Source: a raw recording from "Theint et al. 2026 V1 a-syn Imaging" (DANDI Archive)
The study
The authors inject primary visual cortex (V1) of Thy1-jRGECO1a mice with alpha-synuclein pre-formed fibrils, which seed aggregates like those of Lewy body dementias, or with a control solution, and image the awake mice through a cranial window over the following months.

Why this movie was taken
It is one of many recordings of spontaneous and visually evoked activity, collected to compare treatments over time. Mouse 909, awake and head-fixed, 1 month after injection; the file does not say which injection it got. Two-photon imaging of upper layers of V1. jRGECO1a brightens in neurons and their processes when they fire; it does not report aggregates. Left: fluorescence. Right: same field, rise above baseline (dF/F against each pixel's 30th percentile in this clip, black 0%, white +78%); faint flickering grain is photon noise. By protocol, gratings in one of 8 directions were shown to the opposite eye for 1 s, with 3 s of gray between; onset times and directions are not in the file. Excerpt of 59.6 s, 150 frames, 0.4 s apart, each averaging 4 raw frames; pixels 1.1 µm. Frames rigidly aligned; motion in depth remains.

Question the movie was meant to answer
Which V1 neurons change their activity while gratings are shown, when, and how strongly?

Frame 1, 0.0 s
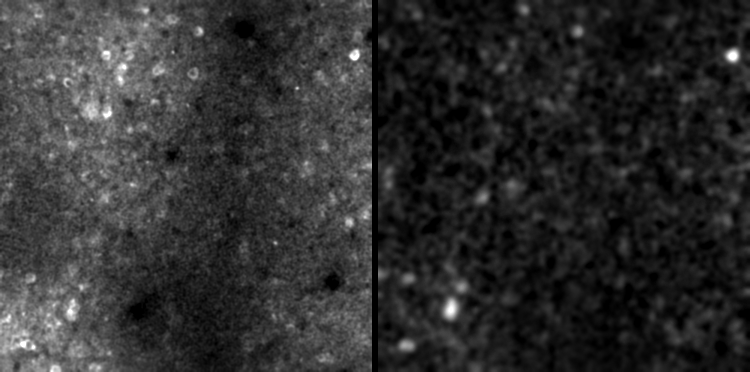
Pyramidal neurons in the upper layers of V1, the main cells that Thy1 lines label, share this field with a neuropil of dendrites and axons too fine to resolve. Many somata appear as rings because jRGECO1a carries a nuclear export signal. The dark round gaps are probably blood vessels in cross-section, and the broad dim band is likely the shadow of a vessel nearer the surface.

When a neuron spikes, calcium enters through voltage-gated channels, binds the sensor and brightens it. In V1 of Thy1-jRGECO1a mice the signal then halves in roughly 110-180 ms [PMC6181368], so a single brief burst can be almost gone one 0.4 s frame later. In mouse V1, orientation-tuned neurons are largely intermingled, so each grating should recruit a scattered subset, alongside activity driven by arousal and movement. Across the study, the question is whether seeded alpha-synuclein changes this activity; this clip alone cannot say.

At the start, activity is sparse. One soma at the field's edge and one elongated source, perhaps two touching cells, in the cluster of bright somata across the dim band are far above their baselines, with a few weaker cells nearby and elsewhere. Most other somata, including several with bright resting fluorescence, and the neuropil stay near baseline. Whether a grating is on is unknown, so these cells may be firing spontaneously or still decaying from earlier spikes.

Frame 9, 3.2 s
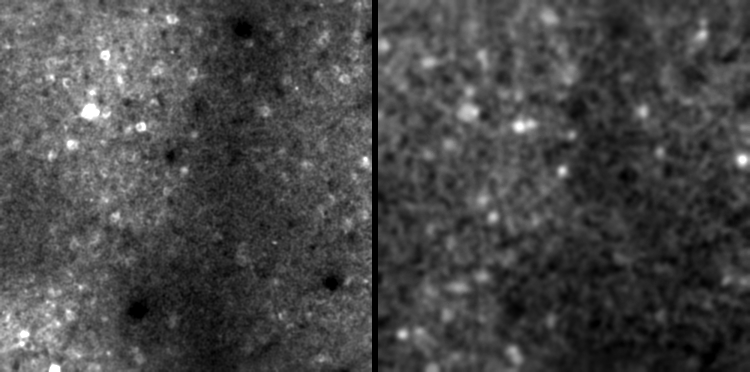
The network passes activity among small, changing groups of neurons, then shifts to a broader rise. Both strongest sources from the start have largely faded by 0.4 s, as expected when spiking stops and a fast sensor releases calcium. A soma in the densely labelled upper region brightens at 0.4 s, and its larger neighbour at 1.2 s. That neighbour rises again at 3.2 s, suggesting two separate bouts of firing. At the far corner a soma that was at baseline at 0.4 s brightens sharply at 0.8 s and lingers to 1.6 s, and a soma in the outer part of the densely labelled region fires at 0.8 and 1.2 s. Between bouts the field is quiet at 1.6 s and nearly so at 2.8 s.

By 3.2 s, many scattered somata rise together with the neuropil, which climbs about 20% above baseline, most in the upper region. One adjacent pair was already weakly raised at 2.8 s, so its activity built up. Shared input, from a grating or from arousal, would produce this pattern. The vessel gaps keep the same edges relative to their surroundings, so nothing shows that the imaged plane moved.

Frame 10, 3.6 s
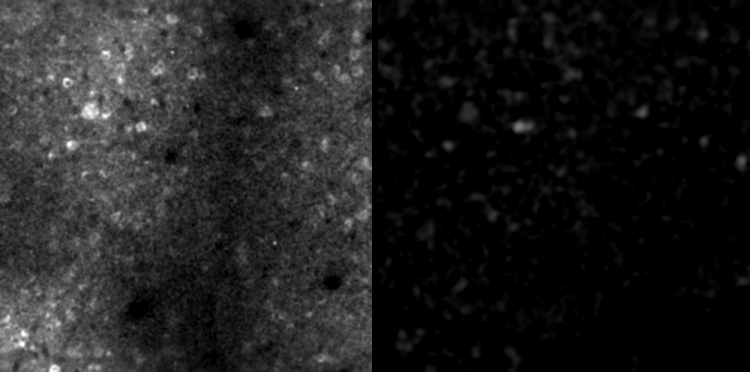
The broad rise ends within a single 0.4 s step: the neuropil returns from about 20% above baseline to baseline across the field, and most of the raised somata fade with it. This is fast, but not too fast for calcium: in V1 of Thy1-jRGECO1a mice the signal halves in roughly 110-180 ms [PMC6181368], so a brief, shared episode of input could clear this completely once spiking stops. Movement in depth is a weaker explanation, because the vessel gaps keep the same relative edges and tiny constant puncta keep their brightness. Nothing here reports whether a grating, arousal or both supplied the input.

A few neurons outlast the drop. The adjacent pair dims by only about a quarter and remains the strongest source, so it probably kept spiking, as its earlier build-up suggested. One soma at the field's edge and two across the dim band also stay weakly raised, and the large bright soma keeps a faint residue.

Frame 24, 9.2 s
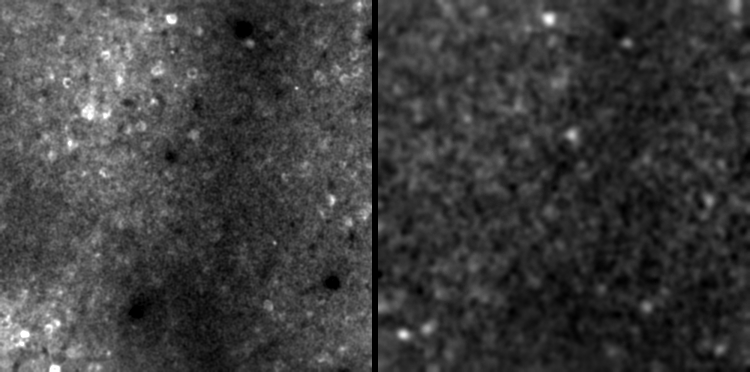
Small, largely different sets of neurons fire in turn, with the network near baseline between them. At 4.0 and 4.4 s one soma in the densely labelled region and a few in the bright cluster stand out; at 4.8 s another in that region and one near the far edge follow, and the far-corner soma fires exactly 4 s after its first transient. By 5.6 s the field is quiet; at 6.4 s one soma near the far edge rises almost alone, and at 7.2 s almost nothing does. Then at 8.4 s a scattered group brightens strongly together, including both far-edge somata seen since 4.8 s. They stand out from a modest neuropil, so calcium entry during firing explains this well. At 8.8 s the far-corner soma fires a third time. Such intermingled recruitment could be a grating response; 4.4 and 8.4 s are one 4 s trial apart, and the corner soma keeps the same interval, but without onset times the link is an inference.

At 9.2 s most of that group has dimmed and other somata stand out, while the neuropil rises diffusely by about 16%, as at 3.2 s. Brief shared input to dendrites and axons would explain this.

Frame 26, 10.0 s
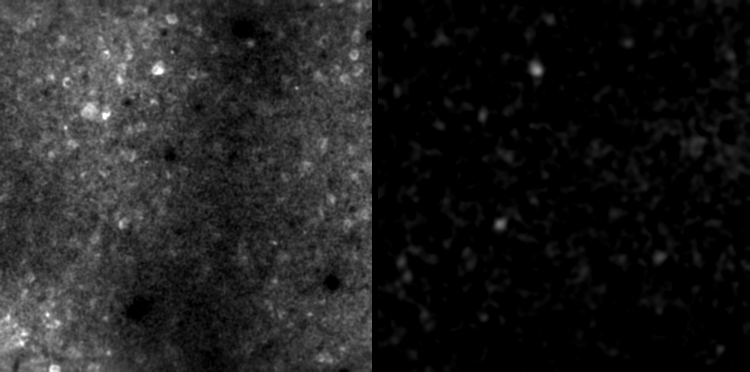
The broad rise collapses again and activity returns to a few neurons at a time. By 9.6 s the neuropil has fallen from about 16% to 4% above baseline, and by 10.0 s it is at baseline. As at 3.6 s, calcium clearance in these neurons is fast enough for this once shared input stops, and the vessel gaps give no sign that the tissue moved in depth.

Against that falling background, one soma in the densely labelled region, a weak ring at 9.2 and 9.6 s, becomes the strongest source at 10.0 s. It was already in view, so a burst of spikes with calcium entry is the likeliest cause. A second soma, lower in the field toward the bright cluster, rises with it, and probably fired too.

The strongest soma of 9.2 s fades stepwise over both intervals, consistent with spiking that tails off. The far-corner soma, which fired at 8.8 s, peaks again at 9.6 s and is gone by 10.0 s, so its response can last for more than one burst.

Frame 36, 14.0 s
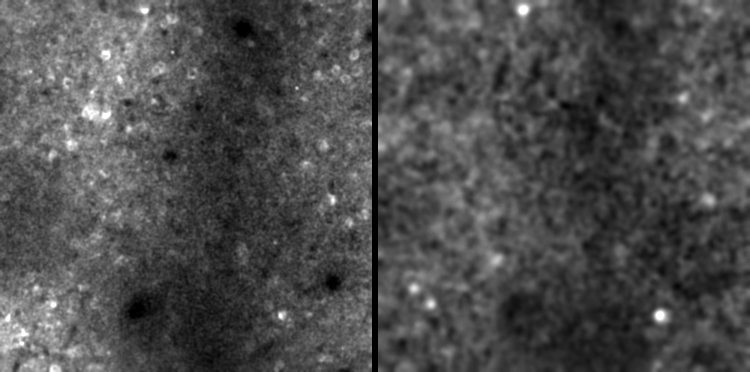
Individual neurons fire in repeated, overlapping bouts before the whole field brightens again. The burst of 10.0 s is gone by 10.8 s. One soma in the densely labelled region then fires three times, at 11.2, 12.0 and 12.8 s, falling well below half of its peak between bouts. A neighbour joins strongly at 12.4 s and again at 13.2 s, as the first fades. At 14.0 s a third nearby soma is bright and both others have dimmed, but the order alone does not show that they drive one another.

Scattered cells rise at 12.0 s, among them a far-edge soma that also fired at 4.8 and 8.4 s, and the far-corner soma fires at 12.8 s. That soma has now fired at 0.8, 4.8, 8.8 and 12.8 s, one protocol trial apart each time, so it is probably following the grating cycle.

The neuropil rises at 13.2 s, falls to baseline at 13.6 s, and rises by about 25% at 14.0 s. Brief shared input, perhaps related to arousal, could explain such swings. One soma beside the dim band and two in the bright cluster stand well above this background, so they probably fired.

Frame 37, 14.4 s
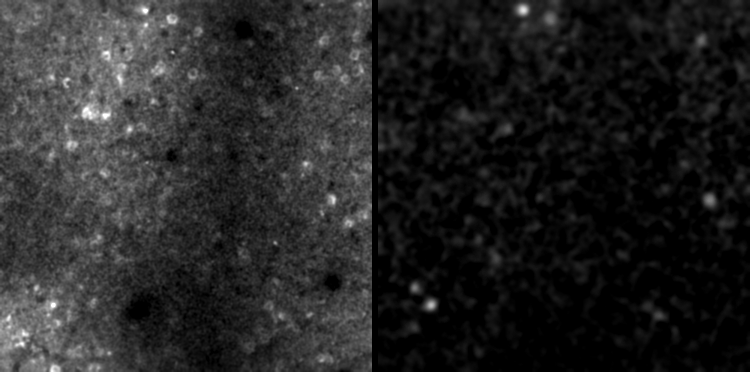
The broad rise ends in one step for the third time, leaving a few neurons above baseline. The neuropil falls from about 25% to 3% within 0.4 s. With a signal that halves in well under 0.2 s in these mice, that is compatible with a brief shared input switching off; the vessel gaps keep their relative edges, so a change of imaging depth is not needed.

The soma beside the dim band drops to about a quarter of its signal. That is what fast calcium clearance predicts after a burst, so the evidence that it fired at 14.0 s stands.

Other neurons outlast the drop. In the densely labelled region, the third soma of the earlier sequence stays strong, so it probably went on spiking. The two in the bright cluster remain clear. A soma across the dim band, near the far edge, holds its level as its surroundings darken, so it probably carries a calcium signal of its own. A soma beside the third one, which fired at 13.2 s, is weakly raised again.

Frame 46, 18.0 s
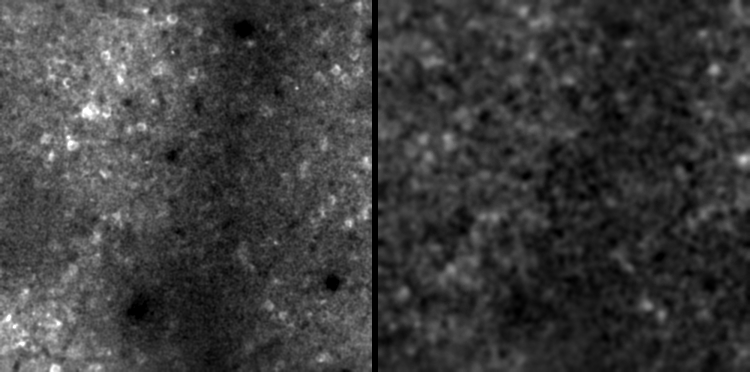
A wave of scattered firing passes through the population, different neurons peaking in turn, before the whole field dims and rebounds. At 14.8 and 15.2 s one soma in the densely labelled region is strong, and it is gone by 15.6 s as its calcium clears. A soma at the dim band peaks at 15.6 s, joined by one toward the bright cluster and by the field-edge soma that was bright at the very start. Another low in the dim band builds stepwise to 16.0 s, when a soma at the outer corner of the densely labelled region also fires. A neuron at the edge of the bright cluster stays intense from 16.0 to 16.8 s, with a thin adjoining process, probably a dendrite, raised too, suggesting repeated spiking with calcium entry in both.

This recruitment centres near 16 s, two trials after the group at 8.4 s, and the far-corner soma follows at 16.8 s, on its own 4 s schedule. Both fit a response to the grating cycle.

At 17.6 s nearly everything returns to baseline. By 18.0 s the neuropil rises by about 16% with few somata standing out, as in the earlier field-wide rises.

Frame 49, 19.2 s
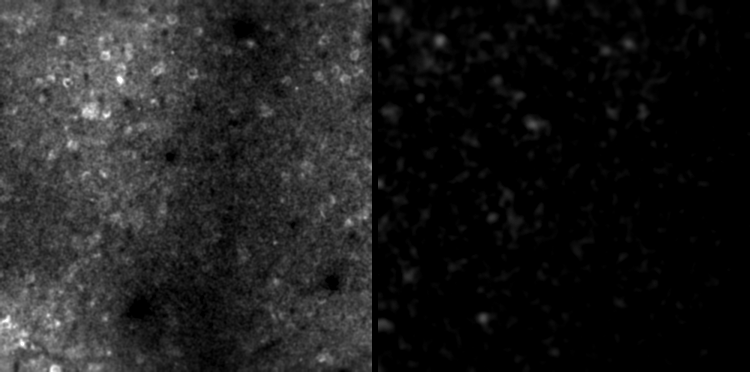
The neuropil swings up and down twice, and one neuron fires strongly through it. The neuropil falls at 18.4 s, rebounds at 18.8 s and is at baseline by 19.2 s. Steps of 10-17% every 0.4 s are fast, but jRGECO1a in these neurons can clear on that scale, and the vessel gaps keep their relative edges. Brief bouts of shared input would fit, whether visual or linked to arousal; nothing recorded here separates them.

At 18.8 s a soma in the densely labelled region, barely visible before, becomes by far the strongest source. By 19.2 s it is a much dimmer soma, at about a third of its peak, while its neighbours look the same throughout. A burst of spikes followed by calcium clearance explains both its rise and its fall. A few other somata are only weakly raised by 19.2 s. An elongated source, perhaps two adjacent cells, stands out only at 18.4 s and probably fired briefly.

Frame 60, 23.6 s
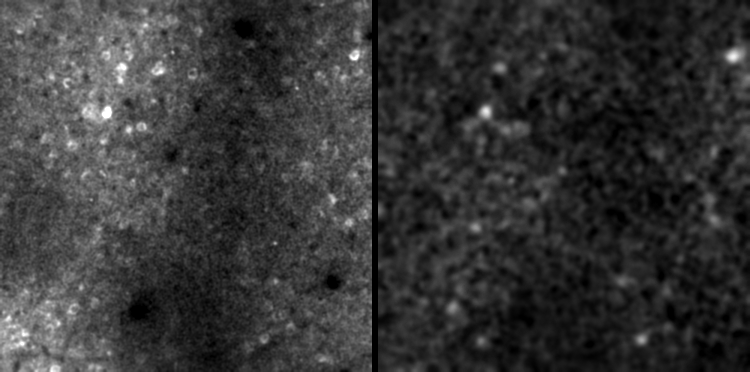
Small, mostly different groups of neurons keep firing in turn. At 20.0 s a scattered group rises, strongest in one soma where the densely labelled region meets the dim band; at 20.4 s two others in that region take over while the neuropil is dark, and by 20.8 s nearly all have gone. The far-corner soma, due at 20.8 s, shows only a weak signal. At 21.6 s other somata stand out, in the densely labelled region, the bright cluster and across the dim band.

At 22.0 s a compact cell on one side of the large bright soma surges, and it is near baseline by 22.8 s. Its surroundings stay dark, so this is a brief burst with calcium entry. Only that part of the large profile brightens, suggesting that it is one cell touching a paler, broader one.

At 23.6 s the large soma's smaller neighbour and a ring-shaped soma at the far edge are strongest, well above a diffuse neuropil rise. Both probably fired. The ring-shaped soma is the field-edge cell that fired near 16 s, two trials earlier. The 20.0 s group also falls one trial after the recruitment near 16 s, so a grating response is plausible, though the neighbours' order does not show that one drove the other.

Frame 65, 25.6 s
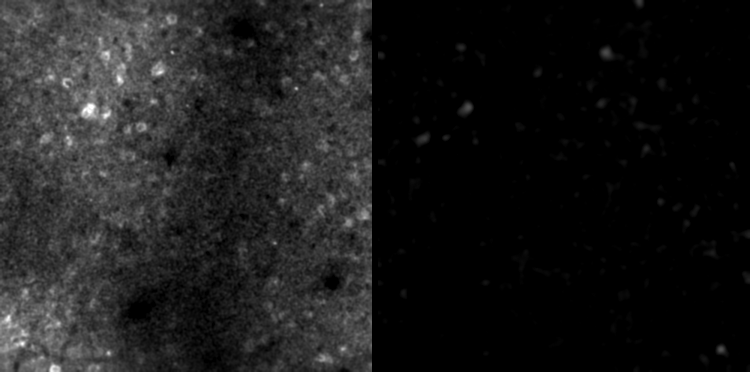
The network falls to its quietest state for several seconds after one last strong burst. The ring-shaped soma at the far edge, already raised at 23.6 s, fills in and becomes the strongest source at 24.0 s, consistent with continued spiking and calcium entry. It drops to about a third by 24.4 s, as fast clearance of calcium predicts. The large soma's smaller neighbour is already near baseline by 24.0 s, while a scattered group in the densely labelled region rises briefly.

The neuropil falls at 24.4 s, rebounds by about 11% at 24.8 s as a different weak set of somata appears, then is below baseline by 25.6 s. The vessel gaps keep their relative edges, so brief shared input fits better than movement in depth.

The far-corner soma rises at 24.8 s, again 4 s on schedule: 0.8, 4.8, 8.8, 12.8 and 16.8 s, a weak response near 20.8 s, and now this. A cell that answers nearly every trial is either broadly tuned or driven by the onset or end of any grating. At 25.6 s it, the large soma and one beside it remain weakly raised.

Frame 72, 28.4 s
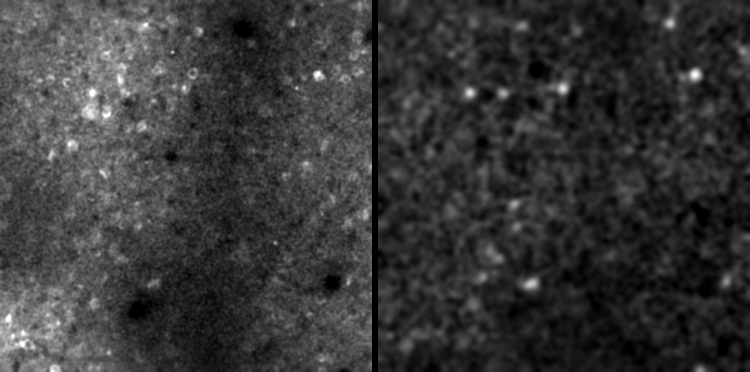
The quiet spell ends as several separated neurons fire together. Little rises at 26.0 s and only weak somata at 26.4 s; at 26.8 s a soma just above the bright cluster fires. By 27.2 s a soma across the dim band near the far edge and two between the densely labelled region and the bright cluster are strong. At 27.6 s the neuropil darkens, yet those two hold and a soma low in the dim band brightens. They rise or persist against the field-wide change, so this is calcium entry during spiking. The pair then fades at 28.0 s and is largely gone by 28.4 s, consistent with calcium clearance.

At 28.4 s the far-edge soma rises again after a dip, showing a second bout, while three in the densely labelled region and one near a lower vessel gap stand out. The neuropil rises by about 14% with them, so shared input may underlie both.

The groups of 27.2 to 28.4 s come two trials after those of 20.0 and 20.4 s, and one trial after those of 23.6 and 24.0 s. That spacing fits a grating response, although the onset times are unknown.

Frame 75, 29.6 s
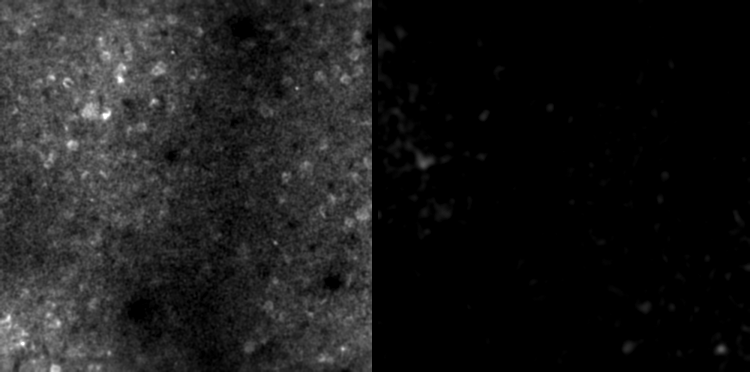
The population drops to near or below baseline in steps over 1.2 s, with only brief signals from a few neurons on the way down. The scattered group of 28.4 s is almost entirely gone by 28.8 s, including the far-edge soma, which shrinks from a compact bright cell to a faint ring. Calcium clears fast enough in these neurons for a short bout to vanish in one frame, so this loss needs no change of focus.

At 28.8 s a soma beside the dim band is strongest and then fades stepwise, consistent with a short burst and calcium decay. The far-corner soma rises with it, again 4 s after its last transient, as does a soma in the outer part of the densely labelled region. The large soma's smaller neighbour and a soma below it peak at 29.2 s. The lower one and the corner soma remain weakly raised at 29.6 s, so both still carry some calcium signal.

By 29.6 s the neuropil is dark nearly everywhere. The vessel gaps keep their relative edges, so this is more likely a lull in shared input than a shift in depth.

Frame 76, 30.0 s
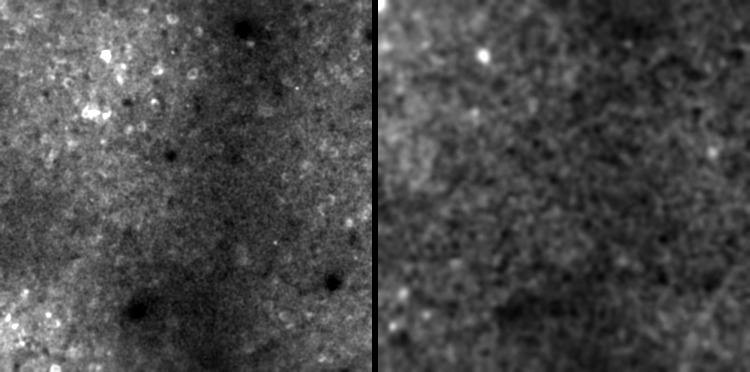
The field rebounds from a dark state in a single 0.4 s step, and one neuron fires strongly during it. The neuropil rises almost everywhere, from below baseline to about 20% above it. The vessel gaps keep their edges relative to this brighter surround and tiny constant puncta do not brighten, so neither a shift in depth nor brighter illumination fits well. Brief, widespread calcium entry in dendrites and axons is likelier; arousal-related input could drive it, but nothing here records arousal.

One soma in the densely labelled region stands far above this background. It was already visible as a modest ring at 29.6 s and is now filled and intense, while a ring-shaped neighbour looks unchanged, so it most likely fired a burst of spikes. A source at the adjoining field corner is also strong and probably active, although its cut-off position limits confidence. Two somata in the bright cluster and one across the dim band rise more weakly.

The lower soma and far-corner soma of 29.6 s have lost their signal, as expected once their calcium clears.

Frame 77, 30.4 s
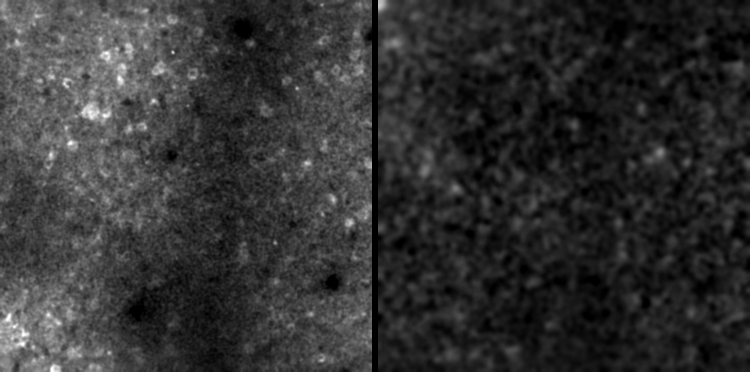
The field-wide signal roughly halves in one 0.4 s step, from about 20% to 10% above baseline, so the neuropil is still clearly raised. A partial fall like this fits decaying calcium, perhaps with some continuing input, and the vessel gaps again keep their relative edges.

The strongest soma of 30.0 s returns from a filled, intense profile to a modest ring, with almost no dF/F signal left above its surroundings. In V1 of Thy1-jRGECO1a mice the signal halves in roughly 110-180 ms [PMC6181368], so a single burst can fade this far in one frame, and the ring-shaped cell beside it has not changed. Its firing therefore still looks real. The two raised somata in the bright cluster and the one across the dim band also lose their signal.

The neuron or process at the field corner dims but stays raised, as slower decay or continued firing would predict, although its cut-off position limits confidence. A few other spots are only weakly raised.

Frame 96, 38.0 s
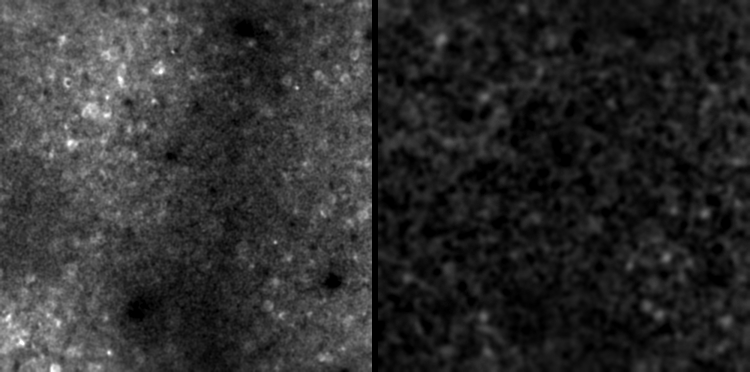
The network darkens, then a strong scattered group fires together, followed by smaller groups. At 31.2 s almost nothing is active and at 31.6 s only a few cells rise. At 32.0 and 32.4 s about ten neurons brighten, from the field edge through the dim band to the bright cluster. At least four of them, including the dim-band soma and the field-edge soma, also fired together at 15.6 to 16.0 s, four trials earlier. The same neurons returning at a multiple of the trial length is good evidence for a grating response, perhaps to a shared orientation. At 32.8 s a cluster soma and one where the densely labelled region meets the dim band persist, and the far-corner soma fires on its 4 s schedule, as it does again at 36.8 s.

At 34.0 and 34.4 s a far-edge pair is active, with a soma beside the bright cluster joining at 34.4 s while the neuropil is almost dark, so spike-driven calcium entry is clear. That soma and the stronger cell of the pair also fired at 27.2 s. At 37.2 and 37.6 s a soma just above the cluster fires almost alone.

By 38.0 s the neuropil rises mildly, with few somata standing out.

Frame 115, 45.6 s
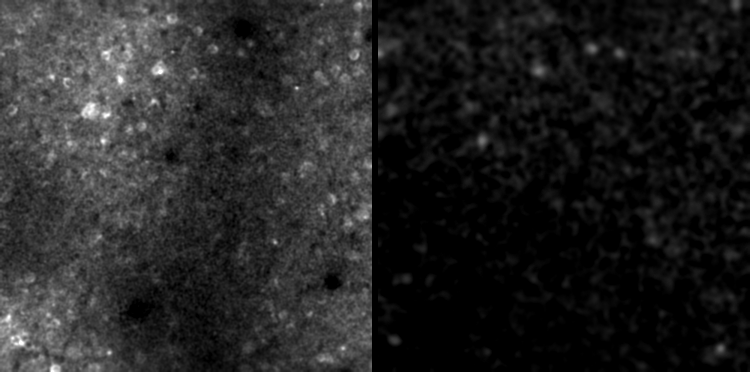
About ten neurons spread across the field fire together in the strongest co-activation of this stretch, after two dark phases. At 38.4 s one soma in the densely labelled region fires, and at 39.2 s it and one in the bright cluster are among several raised. A far-edge group rises at 40.0 s, then the neuropil around the cluster, and at 40.8 s the whole neuropil climbs by about 16%. By 42.4 s the field is at its darkest so far, probably a lull in shared input.

At 43.2 s a soma just above the cluster and one at the far edge are raised. By 44.0 s both are strong, joined by an adjacent pair and others in the densely labelled region; at 44.4 s more cells above the cluster follow. Neuropil stays modest, which shows spike-driven calcium entry. The field-edge soma, the dim-band soma and one toward the cluster also fired together near 15.6 and 32.4 s, 12 to 16 s apart, so this combination recurs at multiples of the trial length. Most have gone by 45.6 s.

The far-corner soma fires at 40.8 and 44.8 s, still one trial apart. Since it follows nearly every trial, it is broadly tuned or responds to a grating's start or end.

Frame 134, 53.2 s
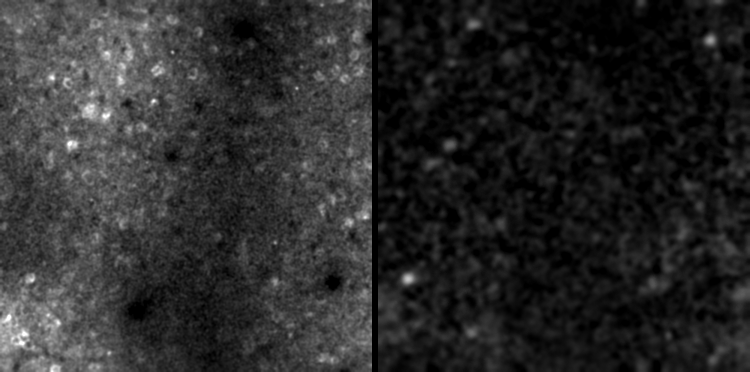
After the earlier co-activation fades, the network becomes very quiet and then recruits scattered neurons in overlapping bouts. Only weak somata and a mild neuropil rise remain at 46.8 s, one soma in the outer densely labelled region fires at 47.2 and 47.6 s, and almost nothing stands out at 48.0 or 49.6 s.

At 50.0 s a soma just above the bright cluster fires very strongly, and it does so again at 51.2 s after a clear dip, so it produced two bursts. A soma in the dim band stays raised from 50.4 to 51.2 s, joined at 50.8 s by a pair at the far edge while the neuropil is dark, favouring calcium entry during spiking. By 52.0 s the dim-band soma has gone. One of the far-edge pair has strengthened into a filled, intense cell, as continued firing would produce, and it is near baseline by 53.2 s. A soma in the densely labelled region, bright at 52.0 s, fades more slowly.

At 53.2 s the strongest source is the soma above the cluster, in a third and weaker bout. The far-corner soma fires at 48.8 s and more weakly at 52.8 s, so it keeps its 4 s rhythm.

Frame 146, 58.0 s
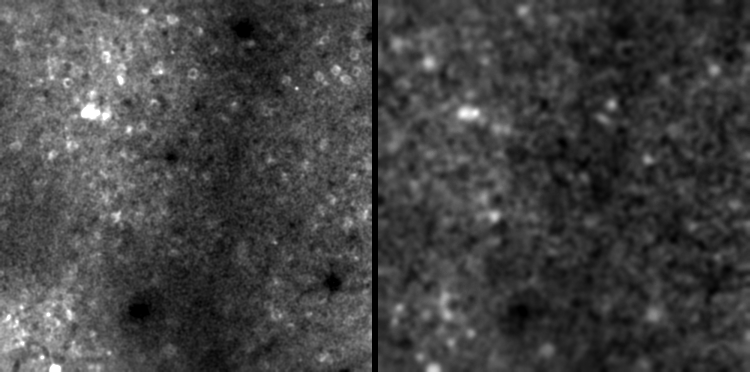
Two strong, brief recruitments of neurons bracket a near-silent phase. The soma above the bright cluster is gone by 54.0 s. At 54.4 s one soma in the densely labelled region, already weakly raised at 54.0 s, becomes filled and intense, and at 54.8 s a second joins it. Weaker somata in and above the bright cluster rise with them. Neuropil increases only modestly, so bursts of spikes with calcium entry are likely. By 55.6 s the first is near baseline and the second is fading, as calcium clearance would allow. Almost nothing is active at 56.4 s. At 56.8 s the far-corner soma fires, again on its 4 s schedule.

At 57.2 s a compact cell on one side of the large soma surges while its surroundings stay fairly dark, and a thin process leading away from it lights up too, probably a dendrite filling with calcium. A smaller soma nearby and one at the far edge join it. By 58.0 s neuropil rises broadly, by about 19%, and the large soma's signal now has two abutting peaks. With one side active alone at 57.2 s and both at 58.0 s, the cell treated as one is probably two touching neurons firing at partly different times.

